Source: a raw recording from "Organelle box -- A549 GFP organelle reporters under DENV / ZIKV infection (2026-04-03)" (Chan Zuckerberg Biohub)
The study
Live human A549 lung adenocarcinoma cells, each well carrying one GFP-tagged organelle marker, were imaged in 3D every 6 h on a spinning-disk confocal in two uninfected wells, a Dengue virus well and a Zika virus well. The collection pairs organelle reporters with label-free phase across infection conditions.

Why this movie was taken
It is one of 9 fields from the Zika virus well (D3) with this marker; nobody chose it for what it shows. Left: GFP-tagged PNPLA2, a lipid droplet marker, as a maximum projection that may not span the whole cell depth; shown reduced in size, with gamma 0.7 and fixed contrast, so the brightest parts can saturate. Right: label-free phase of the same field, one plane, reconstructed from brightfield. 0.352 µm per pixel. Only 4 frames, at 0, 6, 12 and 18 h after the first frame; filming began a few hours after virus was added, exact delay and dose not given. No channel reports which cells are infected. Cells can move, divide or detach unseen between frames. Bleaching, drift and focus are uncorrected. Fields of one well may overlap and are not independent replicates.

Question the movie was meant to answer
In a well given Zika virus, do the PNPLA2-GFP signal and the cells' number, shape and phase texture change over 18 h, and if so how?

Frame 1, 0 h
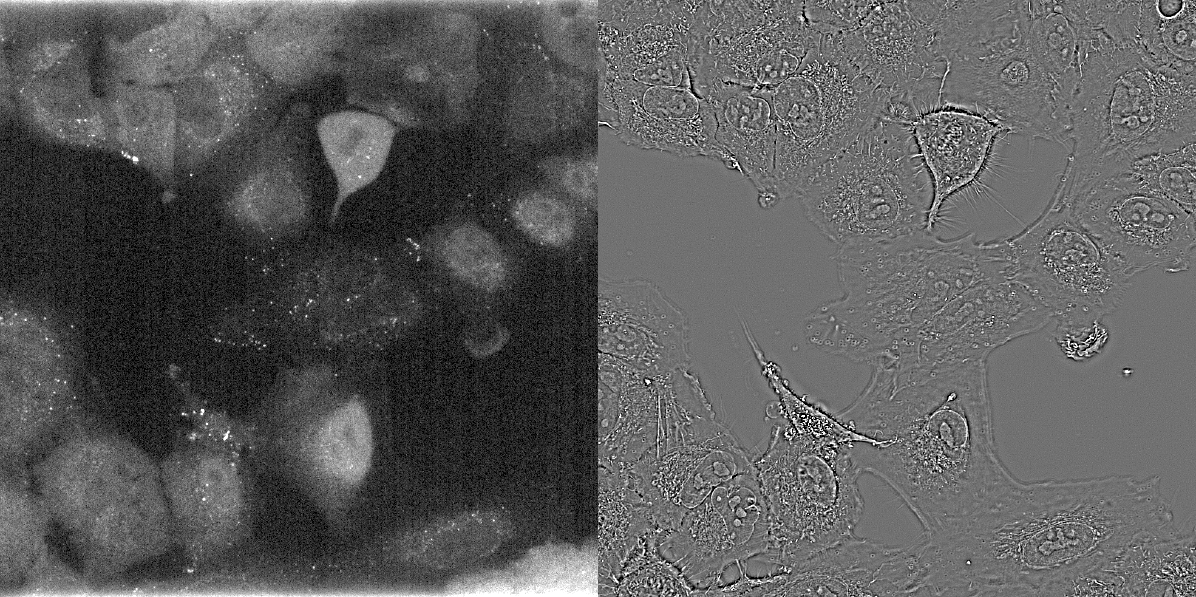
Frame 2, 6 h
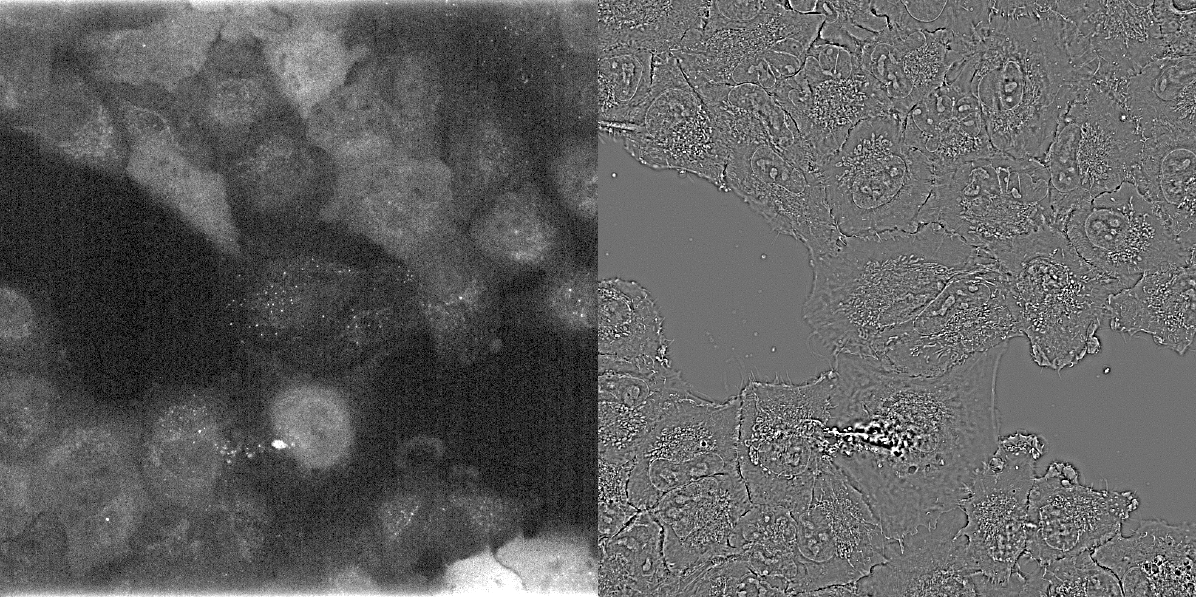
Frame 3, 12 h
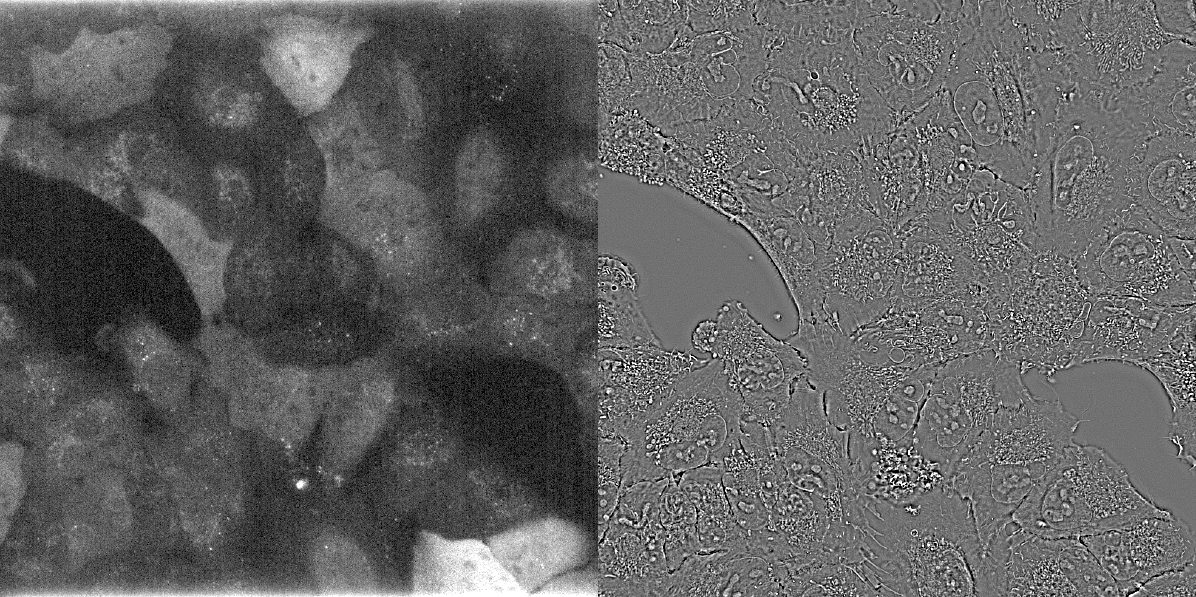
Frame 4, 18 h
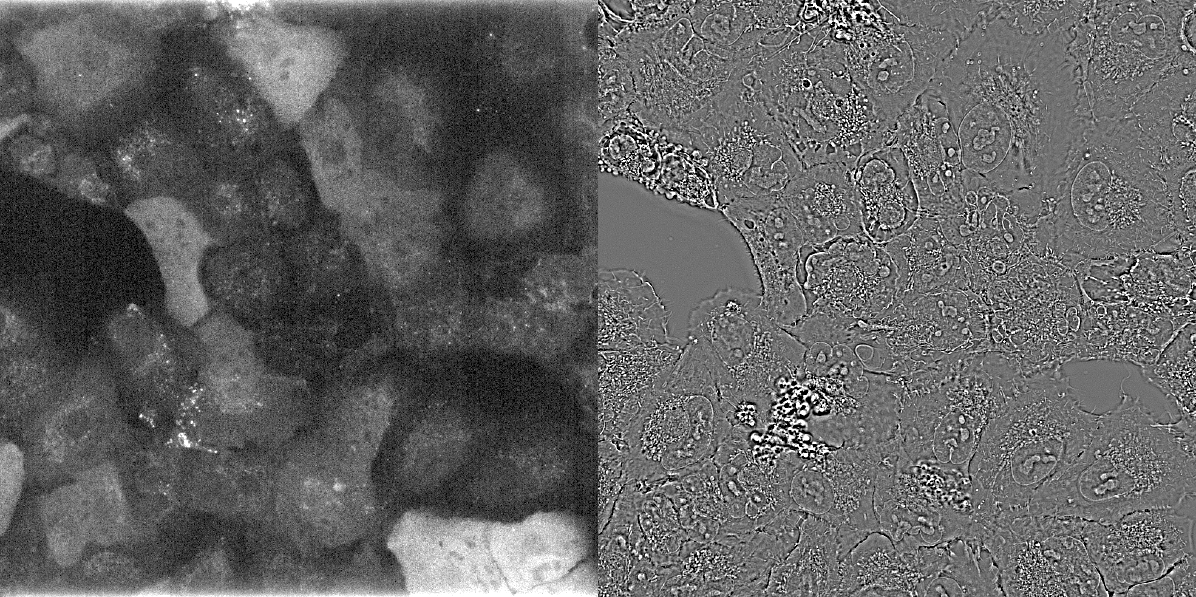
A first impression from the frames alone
Two separate coarse, PNPLA2-punctate masses appear within one six-hour interval in an otherwise closing sheet. At 18 h a large coarse granular mass with intense PNPLA2-GFP puncta lies among living cells near the left gap. A second granular patch with very bright GFP sits at the upper edge. At 12 h neither place held such material, and the cells there looked flat and nucleated. Two near-synchronous losses while the sheet still spreads would fit local death that starts late. The notes report almost no such remains in the uninfected fields. Alternatively, floating debris may have settled, or the remains may have drifted in from outside the field. No marker links either mass to Zika.

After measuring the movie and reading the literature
Coarse cell remains build up in Zika well
Two clumps that look like remains of dying cells do appear between 12 and 18 hours in this Zika-well field, but a similar clump was already there at 6 and 12 hours, and globular clumps also occur late in both other Zika fields opened but were not found in two uninfected fields or one dengue field.

What cannot be tested comes first: there is no death dye, no viral marker, no z-stack and no frame between six-hour steps. Death, infection and uptake are inferred.

Both masses are really there at 18 h and not at those places at 12 h. The larger is a pile of refractile globules of about 805 µm2, dense with PNPLA2-GFP puncta, where flat cells lay before; none of 400 random cell discs matched its puncta. The upper mass is clear in phase, but it is cut by the frame, and its GFP is inflated by an edge band and a bright neighbour; unusual puncta were not shown for it.

The first reader missed that such material is not new at 18 h. A coarse mass with a brilliant GFP body is present at 6 h, is compact at 12 h, and is probably the small patch left at 18 h beside a similarly shaped nucleus. A late start within one interval does not hold for this field.

All three Zika fields opened, this one included, contain globular masses or blebbed cells: 9 of the 12 strict detector hits are such by eye, the rest being living or doubtful cells. Two uninfected fields and one dengue field give none in 12 frames. Uninfected fields stay at zero under seven absolute settings, although dengue gains one or two hits at looser ones, and dividing by each frame's median texture removes the contrast because rounded living cells in one uninfected field then count. Puncta are in excess in 5 of 7 globular strict masses tested. With one Zika well and a rule chosen after looking, a Zika cause is only a little more likely than not (55%); cell death or remains as such is about 75%. Debris settling from elsewhere is the main rival. The GFP is a maximum projection and the phase a single plane, so puncta and globules could lie at different depths.

This is mostly expected. Zika-infected A549 cells round from about 24 h and detach by about 60 h in an impedance study, though another found wild-type A549 confluency unaffected for six days at low dose. The record reports no result. What is left as new is a descriptive detail, PNPLA2 puncta in remains. Whether neighbours shrink the remains is a weak lead: two of four candidates fit and two do not, although airway epithelial cells are known to engulf apoptotic cells. The z-stack, then dense imaging with a death dye and viral marker and blind counts in all fields, would decide.

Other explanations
(1) Remains or debris settling from elsewhere in the well: about 15% as the source of these two masses. For: the large mass is partly out of the phase plane; one ZIKV_0 mass at 12 h has no excess puncta (0.30%), as older debris might. Against: no globular strict masses in comparison fields; undecidable without z. (2) The 6-12 h mass moved 43 µm to become the large 18 h mass: about 5%; a nearer match exists and the 18 h mass is four times larger. (3) Living raised or dividing cells: about 5% for these two, but they do cause detector hits (2-3 of 12 strict hits, and the uninfected hits after normalising); rounded control cells are smooth-edged with diffuse GFP. (4) Ordinary turnover or well differences in density or handling instead of Zika: about 40% as cause; the uninfected fields do contain small fragments, one with bright GFP at 6 h. (5) Display and projection: GFP is a maximum projection and phase one plane, so puncta and globules may be at different depths and overlap only in projection; gamma and saturation (54 saturated GFP pixels in the large mass box) blur intensity. Neither makes globular phase texture. Six-hour sampling could hide movement or arrival.

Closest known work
Nearest: PMC9431523 (opened): Zika MR766 in A549 by impedance; decline with rounding from about 24 h after infection, full detachment about 60 h, later at lower dose. Same cell line and late cytopathic change; differs in bulk readout and known dose, with no lipid-droplet marker or remains. PMC7349056 (opened): wild-type A549 kept confluency for 6 days after low-dose Brazilian Zika, while RIG-I knockout lost it; infected cells showed shrinkage and blebbing. So timing and extent depend on strain, dose and interferon. PMC7381349 (opened): Zika reduces lipid droplet number in Huh-7 (24 h); cytopathic effect in retinal cells at 48 h; other lines, mostly fixed. PMC7448217 (opened): airway epithelial cells engulf apoptotic cells; no virus. PMC6695441 (abstract only): normal tissue cells phagocytose. PMC4722626 (abstract only): lipid droplets as a feature of apoptosis. Left as new: only the descriptive detail of PNPLA2-GFP puncta in coarse remains in a Zika-exposed A549 well.

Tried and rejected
Global drift as cause (rejected). Edge band as whole cause of the upper mass (rejected for phase, partly accepted for GFP). Whole-field punctum counts: no useful specificity; in main 534, 464, 571, 666, but ZIKV_3 falls from 837 to 606 and ZIKV_0 stays 510 to 512. Median phase SD rises in every field over 18 h (main 22 to 39; uninfected 22 to 32 and 13 to 22), so absolute thresholds favour late and denser frames; normalising removes the contrast. The strict rule was chosen after seeing the movies, and the sorting of its 12 hits was by eye and not blind. An earlier draft of this report said all three Zika fields carry strict masses at 18 h; viewing the hits showed that the ZIKV_3 one is a rounded or edge object, so that claim is withdrawn. Two folders (other4, other8) that I had not opened were present in /data and were swept up when the script in a check listed the directory; their identity was not given to me and they are excluded from every count.

